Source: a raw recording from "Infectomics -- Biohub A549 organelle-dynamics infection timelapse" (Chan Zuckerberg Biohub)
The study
Live A549 human lung adenocarcinoma cells carrying a fluorescent organelle reporter and a viral-infection sensor are imaged over time on Mantis, a combined label-free and light-sheet fluorescence microscope. With this marker the archive holds uninfected fields and fields given dengue virus at MOI 5.

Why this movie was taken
It is one of many fields in a systematic collection on organelle dynamics during infection, not chosen for what it shows. This is a dengue field, well C2. Top panel, fluorescence: green is G3BP1, a cytosolic protein that gathers in stress granules; magenta is the mCherry sensor. From general knowledge, not the record, such sensors are anchored in the endoplasmic reticulum and enter the nucleus once the viral protease cuts them. Bottom panel: label-free phase of the same field, one plane. 125 frames, 10 min apart, 4.5 to 25.17 h after infection; 0.177 µm per pixel. Fluorescence is a projection that may not span the whole cell depth, shown with gamma 0.7 and fixed contrast; bright parts can saturate. Bleaching, drift and focus are uncorrected. Fields of one well may overlap.

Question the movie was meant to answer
Do the distributions of G3BP1 and the sensor, and the cells' appearance, change over these hours, and if so when and in which cells?

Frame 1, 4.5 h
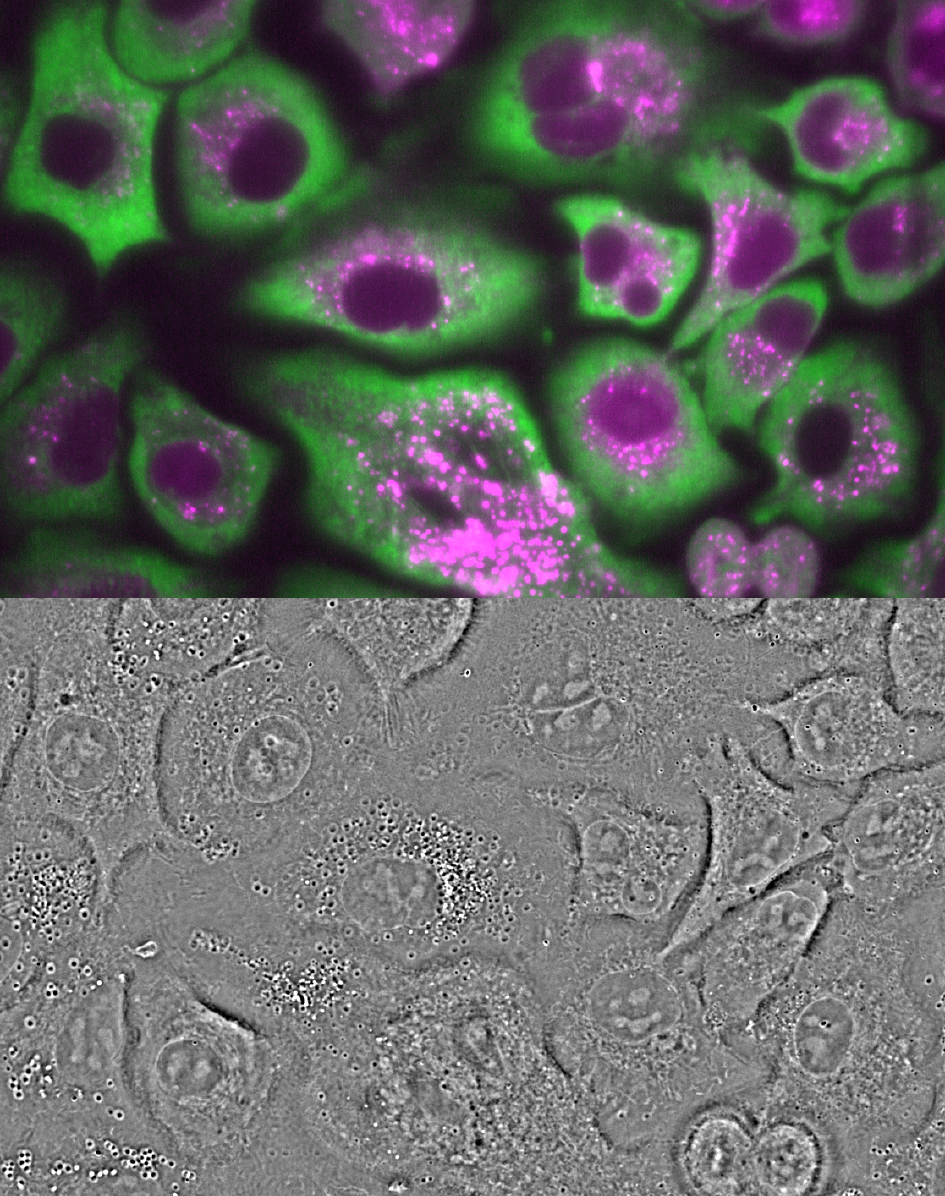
These A549 lung epithelial cells are at an early stage of possible dengue infection, and none shows a stress response. G3BP1, an RNA-binding protein that condenses with stalled mRNAs into stress granules when translation initiation is blocked, is spread smoothly through the cytoplasm and excluded from nuclei, as expected of cells that are translating normally. Dengue's RNA genome is translated at the ER, and the viral NS2B-3 protease cuts the polyprotein. The same protease should release the mCherry sensor from the ER into the nucleus, so nuclear mCherry would report viral protein production.

At 4.5 h most sensor lies around the nuclei, partly in bright puncta that are probably lysosomes or aggregates of overexpressed protein; one large cell is packed with them. Several nuclei already carry moderate diffuse mCherry, while others are dark. This early, that is more likely uncut leakage, free mCherry or out-of-focus signal than protease activity, so each cell must be judged against its own start.

Phase shows flat, attached cells with intact nuclear outlines and distinct nucleoli. Some hold clusters of refractile granules, perhaps lipid droplets. A rounded pair at the lower edge is probably two daughters of a recent division, suggesting the culture is still proliferating.

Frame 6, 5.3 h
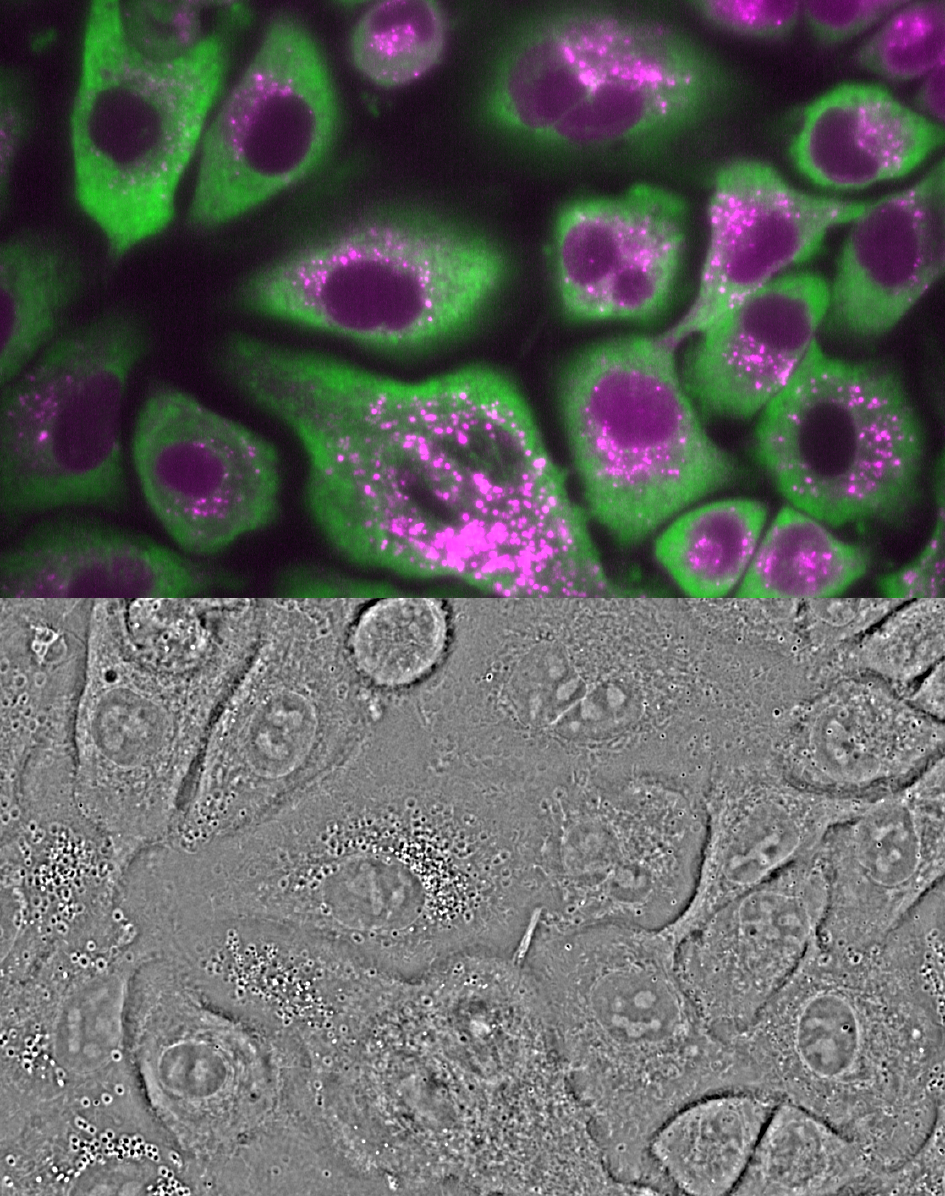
The rounded pair near the lower edge is now clearly two daughter cells leaving mitosis, as suspected. They separate, flatten against each other and regain G3BP1-rich cytoplasm around their nuclei. Diffuse mCherry first concentrates in compact, bar-like nuclei at about 4.7-4.8 h, then fills them as they round out. A soluble, import-competent pool of sensor, mixed with cytoplasm while the envelope was open, was probably reimported. Division can thus move mCherry into nuclei without viral protease, but the mother's nucleus was never seen, so this is not evidence of a gain; in uninfected fields of the same experiment daughters regain only their mother's dim nuclear level.

Near the upper edge, one spread cell rounds up by 4.7 h and remains round, and a granule-rich neighbour rounds by about 5.0 h. Mitotic entry and detachment are both possible, since no division is visible. The two upper-left cells narrow and shift, consistent with ordinary migration.

Elsewhere G3BP1 stays diffuse, without stress granules, and no interphase nucleus clearly gains mCherry over its own start. The darkest nucleus stays dark, so there is no evidence yet of protease activity.

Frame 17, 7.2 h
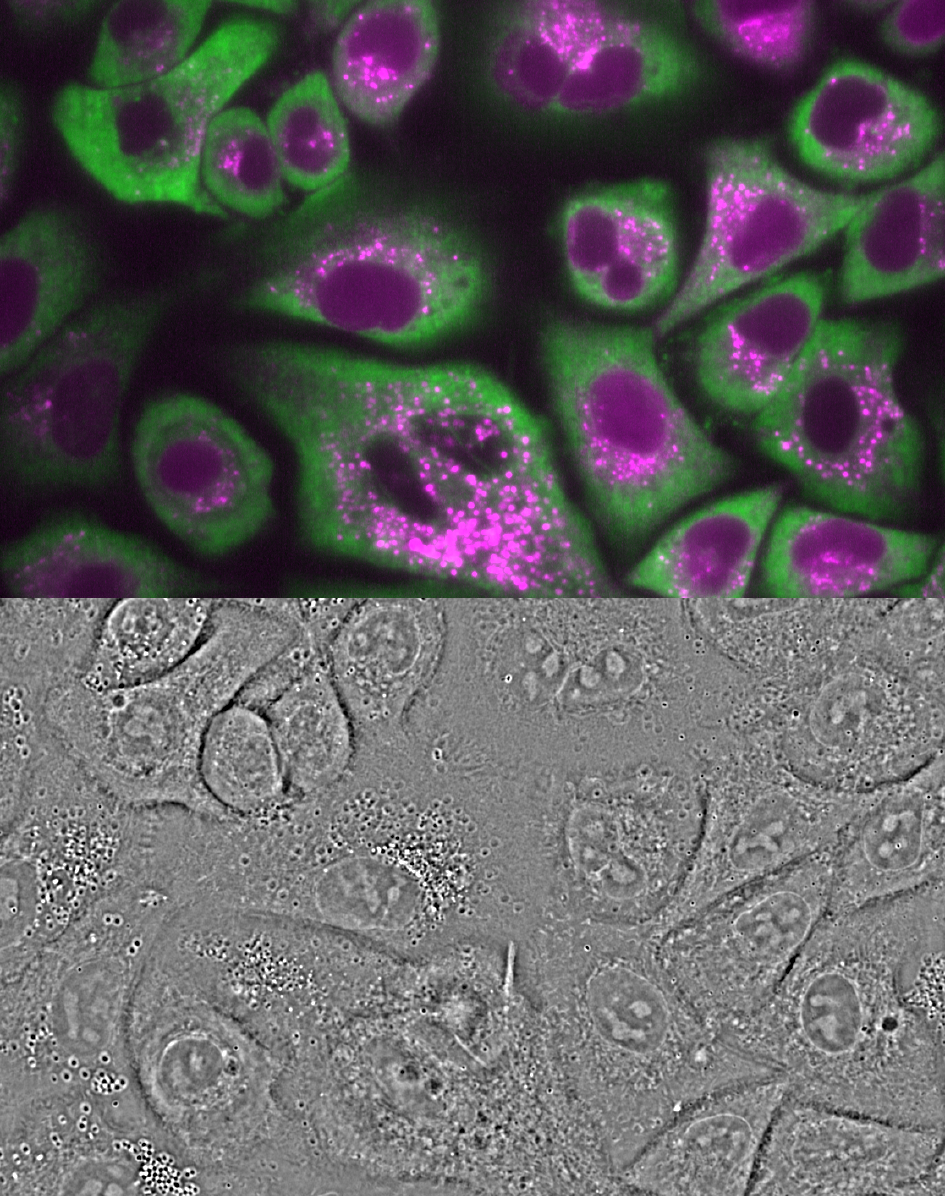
The culture keeps cycling, and another division explains the clearest change in the sensor. The right-hand cell of the upper-left pair, still spread at 6.2 h, rounds by 6.3 h, its G3BP1 and diffuse mCherry mixing as the nuclear boundary is lost. It has cleaved by 6.7 h, and by 7.2 h the daughters flatten against each other with mCherry-filled nuclei. Reimport of a soluble sensor pool explains this timing without viral cleavage. The mother's nucleus stayed dark until it rounded, so nearing mitosis does not by itself load a nucleus with sensor. Its earlier narrowing, read as migration, may have been early pre-mitotic retraction.

The round cell at the upper edge re-spreads from 5.7 h with an intact nucleus, so it was not dying; it may be a mitotic daughter whose sister lies outside the field. The lower daughters continue spreading as their nuclei enlarge.

In interphase cells G3BP1 stays diffuse, giving no sign of stalled translation. The darkest nuclei, including those of the puncta-packed cell, remain dark, so protease activity is still undetected.

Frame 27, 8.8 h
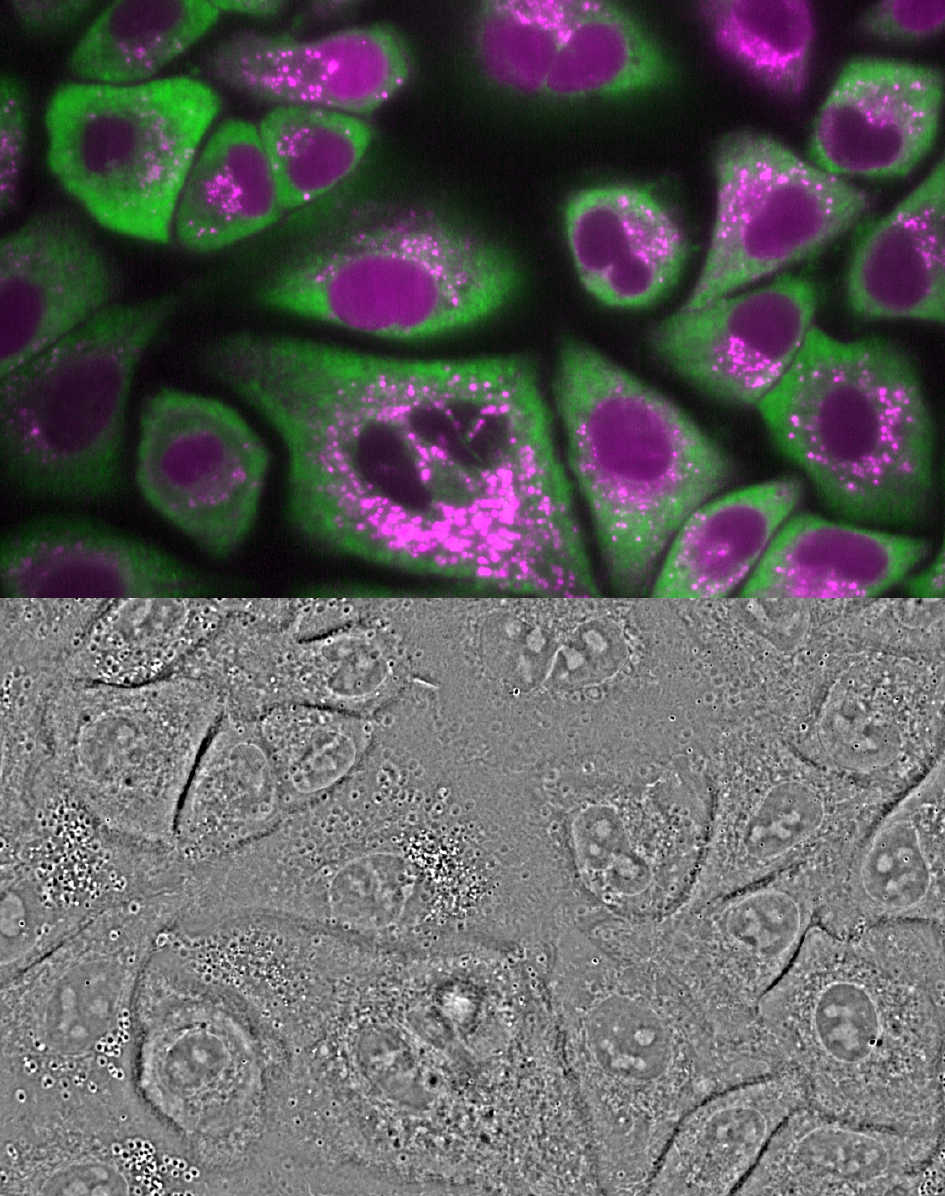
Sensor now seems to be reaching nuclei without division. In the central cell above the puncta-packed one, nuclear mCherry has climbed from about 7 h and by 8.8 h is roughly double its own start, while phase shows its nuclear outline intact and nucleoli present throughout. The elongating cell near the top edge gains as much from about 8 h. The polygonal cell near the lower right, which began with one of the darkest nuclei, also doubles, though it is still dim. The small cell below and to the left of the central cell does not gain, and uninfected nuclei in the same experiment stay flat or fall over these hours, so a field-wide brightness change is unlikely. Protease cleavage is the first plausible explanation, though focus or shape change could contribute in any one cell. The puncta-packed cell's nuclei stay dark.

The recent daughters spread side by side, keeping their sensor puncta clustered beside the nuclei; their nuclei are already about twice as bright as their mother's dark nucleus. Their G3BP1-rich neighbour draws in its extension and becomes compact against them by 8.0 h, probably ordinary motility. G3BP1 remains diffuse, so no stress-granule response accompanies the possible viral activity.

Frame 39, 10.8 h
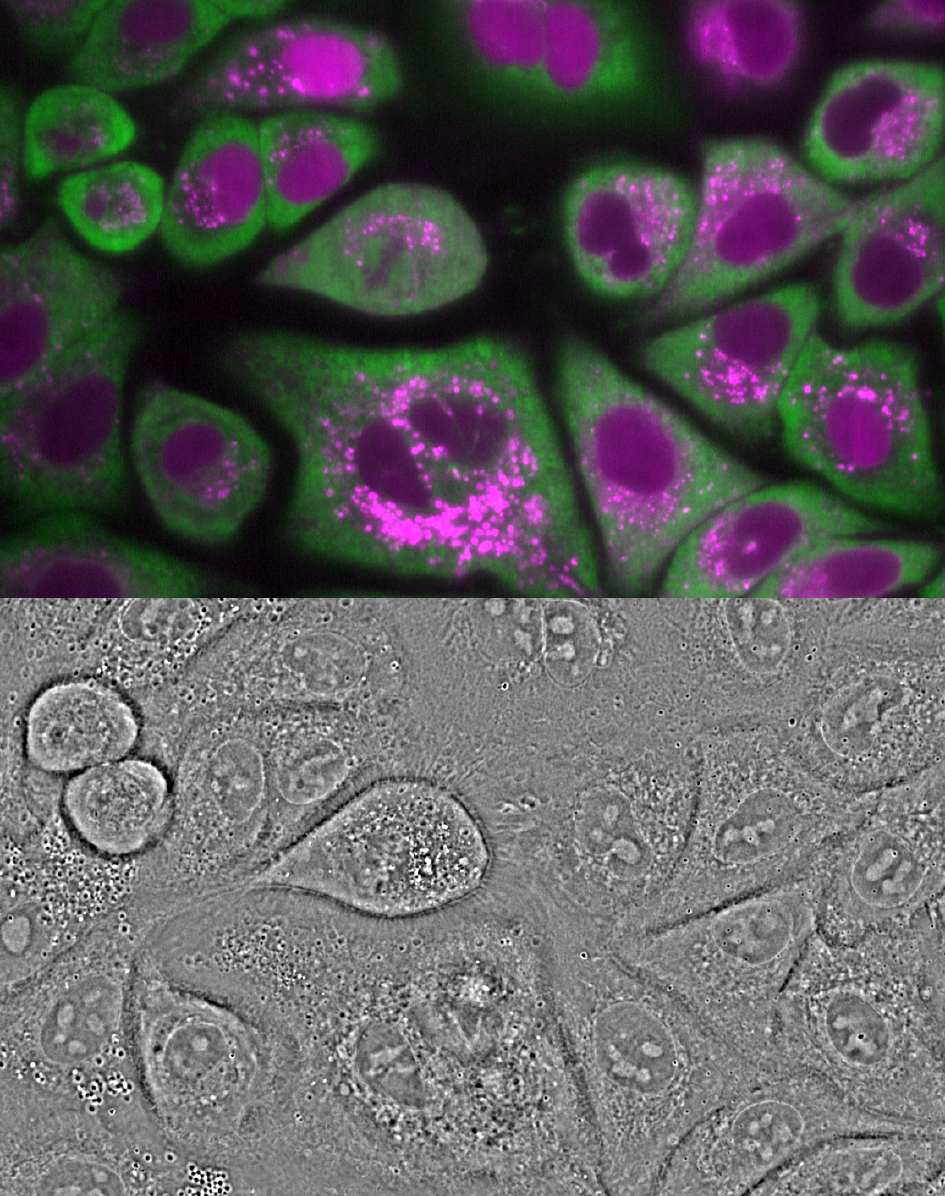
The strongest candidate for protease cleavage has entered mitosis. In the central cell, nuclear mCherry reaches more than three times its starting level by 10.2 h and drops by about a third at 10.5 h as the nuclear outline fades in phase. By 10.8 h the cell has rounded into a teardrop with a trailing tail, mCherry and G3BP1 mix throughout, and a faint irregular dark patch probably marks condensed chromosomes. Approaching division is a poor explanation for that rise: the upper-left cell's nucleus stayed dark until it rounded at 6.3 h, and uninfected cells of the same experiment also keep dim nuclei up to mitosis. Release of sensor by protease therefore remains plausible, though infection is not proven.

The G3BP1-rich cell beside the earlier daughters narrows, rounds by 9.8 h and has cleaved by 10.2 h; its earlier retraction may therefore have been pre-mitotic. Its daughters remain round, with small nuclei re-forming by 10.8 h.

The elongated upper cell now has the brightest interphase nucleus, about three times its start, with its outline intact. The polygonal lower-right cell's nucleus has risen about fourfold from its very dark start. The puncta-packed cell's nuclei have barely changed, and no cell forms stress granules.

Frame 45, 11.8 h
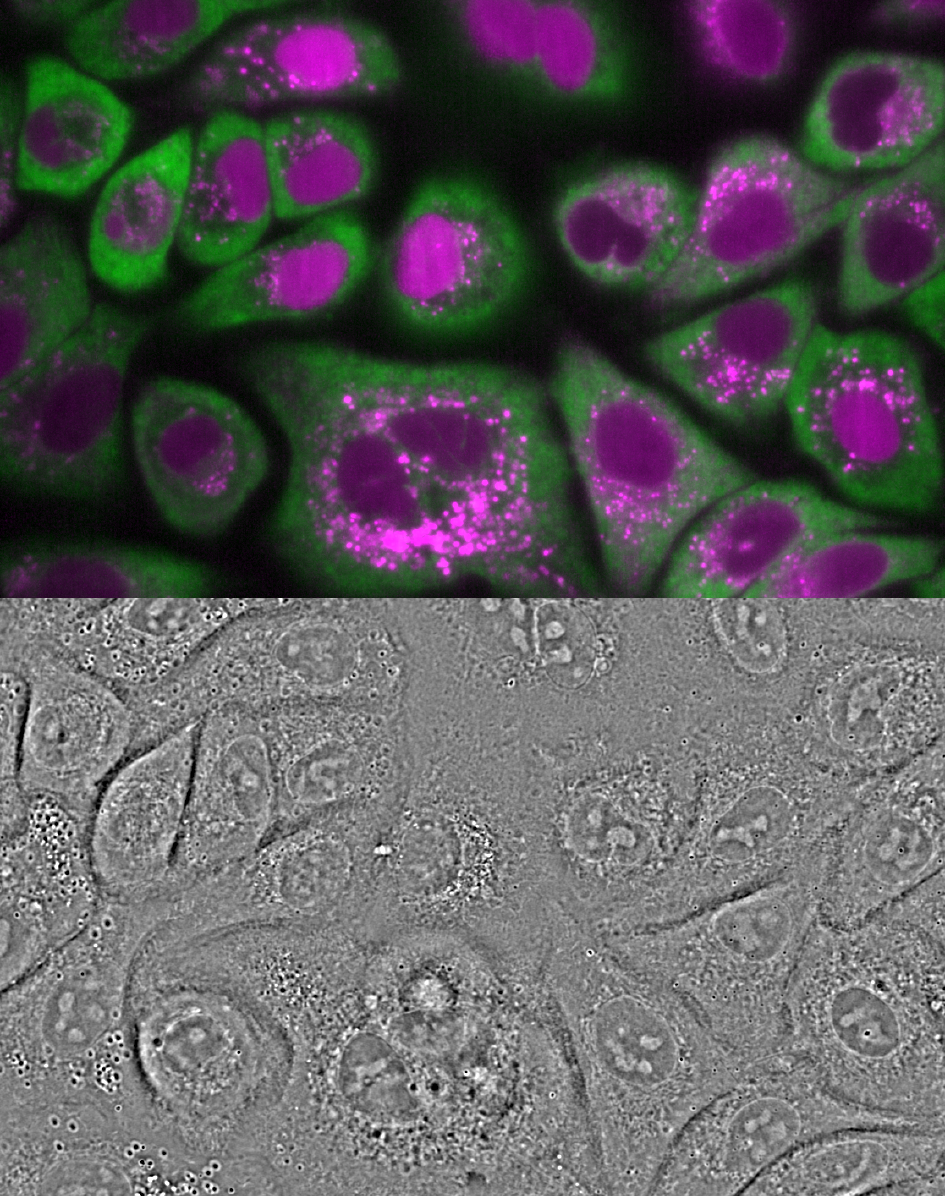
The central cell completes division, and its daughters rapidly pull soluble sensor into their new nuclei. It rounds fully by 11.0 h and has cleaved by 11.2 h, with the right daughter larger and inheriting more sensor puncta. Nuclear mCherry then climbs from 11.3 to 11.8 h while the mixed cytoplasm clears of sensor, as expected of reimport through a re-formed envelope.

The G3BP1-rich sister pair re-spreads alongside, yet its nuclei stay much dimmer. Mitosis redistributes soluble sensor but need not create it, so the central lineage probably carried a larger soluble pool. That fits its steep nuclear gain in the hours before division and keeps protease cleavage in play, though higher sensor expression or free mCherry would also contribute.

In interphase, the rounded-polygonal cell near the lower right keeps gaining nuclear mCherry, now about five times its dark start after a climb that began around 8 h. Its nuclear outline and nucleoli are intact, making it a strong candidate, and so long a rise fits neither a focus jump nor a brief pre-mitotic change. The puncta-packed cell's nuclei are still dim, and G3BP1 stays diffuse, without stress granules.

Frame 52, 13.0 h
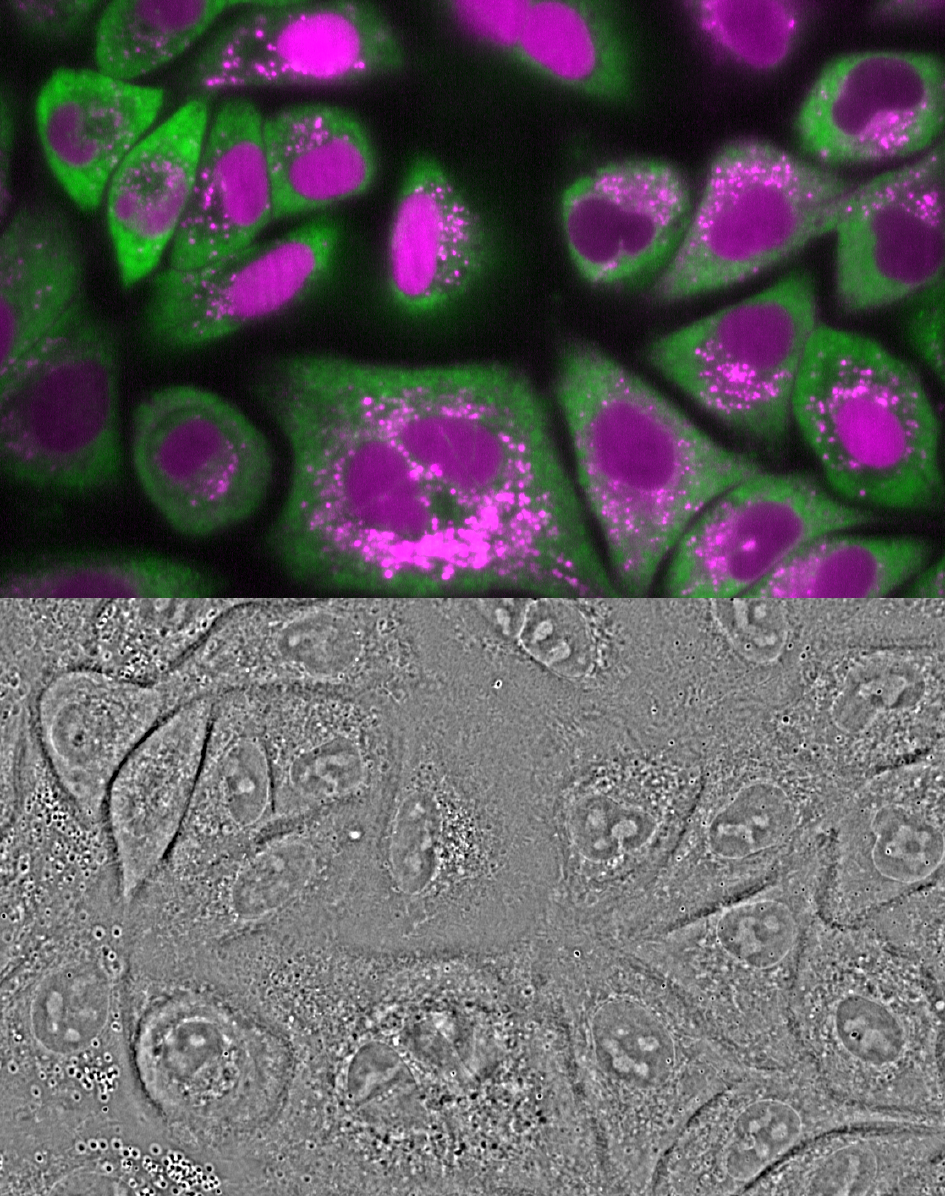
The puncta-packed cell, whose nuclei had stayed dim, now gains nuclear mCherry without dividing. Both nuclei brighten gradually, about doubling between 11.8 and 13.0 h, and keep their boundaries, so import of newly released sensor fits better than post-mitotic mixing. Viral protease cleavage is a plausible source, but leakage from its heavy sensor load or shedding from the puncta would look similar. A focus shift is a weaker explanation: the rounded refractile structure beside its upper nucleus blurs in phase but stays in place, and the small rounded neighbour and the kidney-shaped nuclei at upper right rise only by about a third to a half. Uninfected nuclei drift up by up to about half over the same time, so those smaller gains may be field-wide.

The central daughters flatten and move apart; their nuclei lengthen, nucleoli become visible again, and mCherry remains strongly nuclear, so reimport was retained rather than transient. The elongated upper cell and the lower-right candidate also stay bright with intact nuclei, and neither rounds, which weakens a pre-mitotic explanation for both.

G3BP1 remains diffuse, so no cell shows stress granules despite these possible signs of protease activity.

